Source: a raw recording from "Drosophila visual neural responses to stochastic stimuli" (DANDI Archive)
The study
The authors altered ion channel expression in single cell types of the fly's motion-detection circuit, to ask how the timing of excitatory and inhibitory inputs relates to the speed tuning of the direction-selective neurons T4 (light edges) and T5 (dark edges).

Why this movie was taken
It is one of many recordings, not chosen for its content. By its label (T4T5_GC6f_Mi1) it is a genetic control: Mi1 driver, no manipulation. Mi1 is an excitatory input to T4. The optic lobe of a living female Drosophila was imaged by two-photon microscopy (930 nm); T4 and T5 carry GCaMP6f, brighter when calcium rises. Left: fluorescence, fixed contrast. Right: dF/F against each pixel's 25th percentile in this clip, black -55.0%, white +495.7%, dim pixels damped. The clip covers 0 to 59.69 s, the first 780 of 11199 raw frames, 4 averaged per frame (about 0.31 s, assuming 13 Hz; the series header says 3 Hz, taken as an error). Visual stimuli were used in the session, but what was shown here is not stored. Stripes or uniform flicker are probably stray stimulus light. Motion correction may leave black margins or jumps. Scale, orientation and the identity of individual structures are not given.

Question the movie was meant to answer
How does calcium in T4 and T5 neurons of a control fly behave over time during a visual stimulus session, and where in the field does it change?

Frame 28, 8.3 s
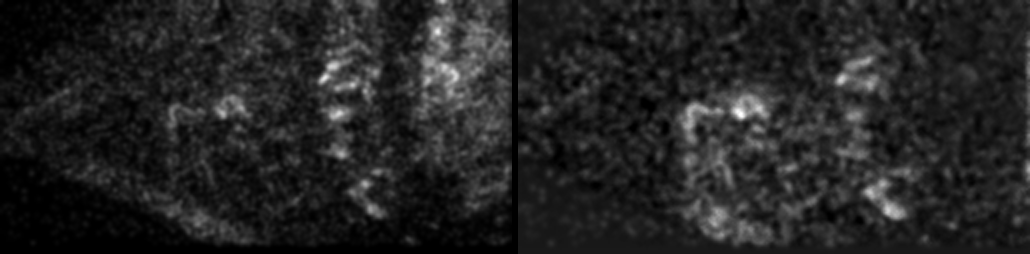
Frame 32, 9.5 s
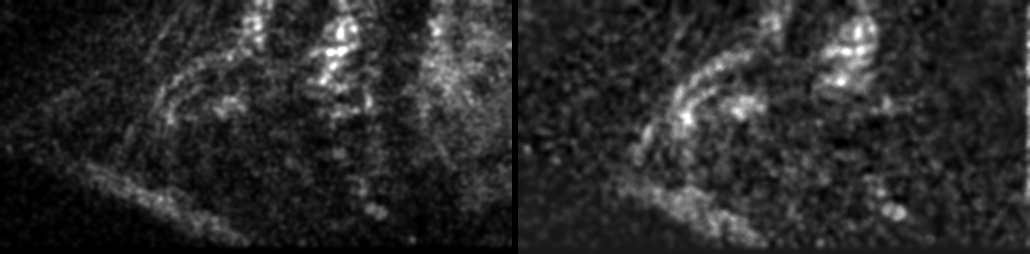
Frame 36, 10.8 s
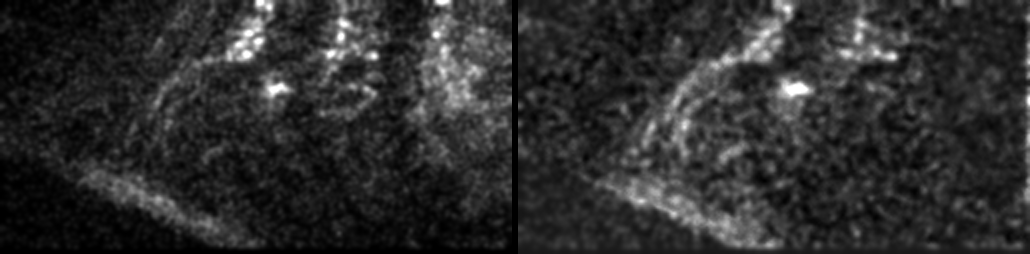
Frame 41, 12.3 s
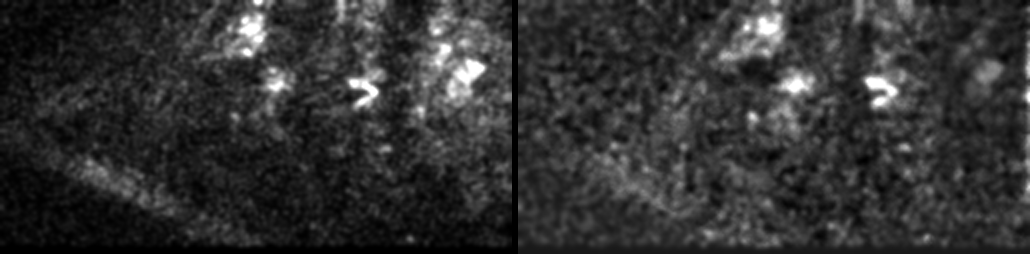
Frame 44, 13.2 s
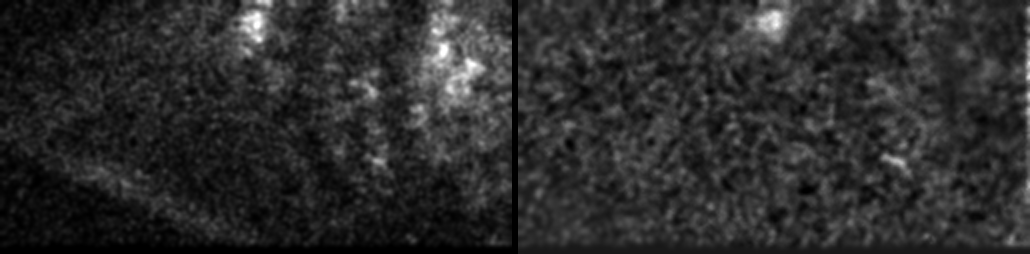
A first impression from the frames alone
A calcium front appears to travel along the lower margin toward the tapered tip during brightening, and may reverse in the alternate version. Seen in frames: the notes treat the lower margin as one responding strip, but the contact sheets show its brightest part changing place. At 8.3 s it is at the end nearest the band. By 9.5-10.8 s it lies further along, and by 11.7-12.3 s it is closer to the tip. The same order recurs at 56.3, 57.2, 57.8, 58.5 and 59.7 s. The feet of the curved processes move the same way. In the alternate brightening, signal is tipward by 33.2 s, but the remaining signal and a thin process lie back toward the other end at 34.2 s. Inference: the strip could be a retinotopic ON layer, perhaps T4 dendrites or axons entering it, crossed by a light edge over about 4 s. It would then give a nearly one-dimensional readout of edge position. The positions are judged by eye, not measured.

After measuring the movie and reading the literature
Calcium front sweeps along one visual layer
In one fly, in all three gradual brightenings recorded, calcium rose first at one end of a thin strip in the visual brain and reached the other end about 1.5 to 3.5 seconds later, as would be expected if a moving light edge crossed an ordered map of visual space, although what was on the screen is not recorded.

What moved the front could not be tested: there is no stimulus log, so it was never compared with an edge's speed or direction. The front itself is real. In 3 of 3 brightenings of this fly, calcium along the thin lower margin rises first at the end nearest the bands and later toward the tip: 7.8 to 11.6 s, 31.7 to 32.8 s and 56.0 to 59.0 s, the last cut off by the end of the clip. If the whole strip had risen together, noise would not give this: 0 of 2000 simulated runs in each epoch, while a planted 2 s front was recovered.

The image processing is an unlikely source. It is one plane, with no depth projection; four raw frames are averaged, 0.31 s, and the delays are 1.3 to 3.3 s. Registration shifts are under half a pixel and the order survives without stray-light subtraction. The excerpt limits the claim to three brightenings.

The proposed reversal came out mostly against. In epoch 2 onset runs the same way, only faster; the later activity then retreats from the tip. The feet of the curved processes follow only roughly.

The simplest biology is a light edge crossing the fly's view and recruiting T4 dendrites in medulla layer 10 column by column. Stray light climbs during the front and stays high while the strip falls silent, so the cells follow change, not level. The opposite margin responds most when light falls, as T5 dendrites would. Identity is inferred from shape and polarity. Against a pure light edge, the tip half also responds at the end of each light fall, up to 1.57 dF/F, and at the clip's start. A luminance ramp with graded thresholds, or several stimuli in a row, remains possible.

Of five other movies, one control fly shows an ordered front in 2 of 3 brightenings; a Tm3 control shows two stretches in sequence once, in opposite image order; three could not test it. The claim covers no wider group than this.

The source paper could not be read. The nearest paper opened, PMC8769539, uses moving edges and response timing to separate T4/T5 terminals that it calls retinotopic, and others place T4 in medulla layer 10 with ON-edge responses. What is left as new is only a display: a measured front along one presumed dendrite layer. Real, and ordinary.

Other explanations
1. Stray light or registration artefact: under 2%. Order survives without subtraction; shifts at most 0.4 px.
2. Simultaneous onset with unequal amplitude and noise: rejected, 0 of 2000 in each epoch.
3. Slow whole-screen luminance ramp with graded thresholds along the strip: about 10%. It fits the gradual stray light and the same onset direction in all three epochs. Against: epoch 1 responses end in order (half-fall 9.5 to 12.6 s) while light stays high; but this order is absent in epoch 2 and untestable in epoch 3.
4. Activity spreading through tissue independently of stimulus motion: about 3%. Onset is locked to the light cycle and delay differs between epochs (3.3 against 1.3 s).
5. Several stimuli or directions in sequence rather than one edge: about 15%, compatible with retinotopy. Suggested by two-part responses at the far end and several bands active in one epoch, and the second wave in rec_15982880.
6. Strip made of T4 axons rather than dendrites: possible; would not change the retinotopic reading.

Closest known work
Nearest: PMC8769539 (opened; Henning et al. 2022): GCaMP6f in T4/T5 axon terminals, full-contrast ON and OFF edges at 20 deg/s; receptive-field centres mapped, T4/T5 called retinotopically organised, response timing used to cluster pixels. Same: T4/T5, GCaMP6f, response time depends on place. Differs: lobula plate axons, not the medulla strip. What is left as new: only the display, an onset-time front along one presumed dendrite layer.
PMC13211874 (opened): same method; clusters on pixel position and timing; a screen about 80 deg wide at 20 deg/s is crossed in about 4 s (my arithmetic), another laboratory.
PMC13096777 (opened): T4 dendrites imaged in the medulla, receptive fields measured; solitary cells, no population front.
PMC7069908 (opened): review; T4 in medulla layer 10, ON edges; CT1 terminals give retinotopic ON responses in the medulla.
PMC5582866 (opened): optic lobe columnar and retinotopic.
PMC5047565 (opened): lobula plate response regions to gratings; only suggests retinotopy.
PMC8371135 (opened): no match to my search words.

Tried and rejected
Not possible: comparison with edge speed and direction (no logs); all brightenings of the 11199 raw frames (only 780 available).
Rejected: stray light; movement in the three windows; simultaneous onset.
Came out against the finding: onset reversal in epoch 2, not found, only a later return of the centroid. An OFF-edge front along the opposite margin is not established. Ordered decay only in epoch 1.
Uninformative: rank-1 fraction 0.89-0.93. Replaced: the first whole-strip correlation in rec_15982880 (0.83, -0.05, -0.14), which mixed two waves and lost margins, by a masked first-wave measure whose time windows I chose after seeing the kymograph.

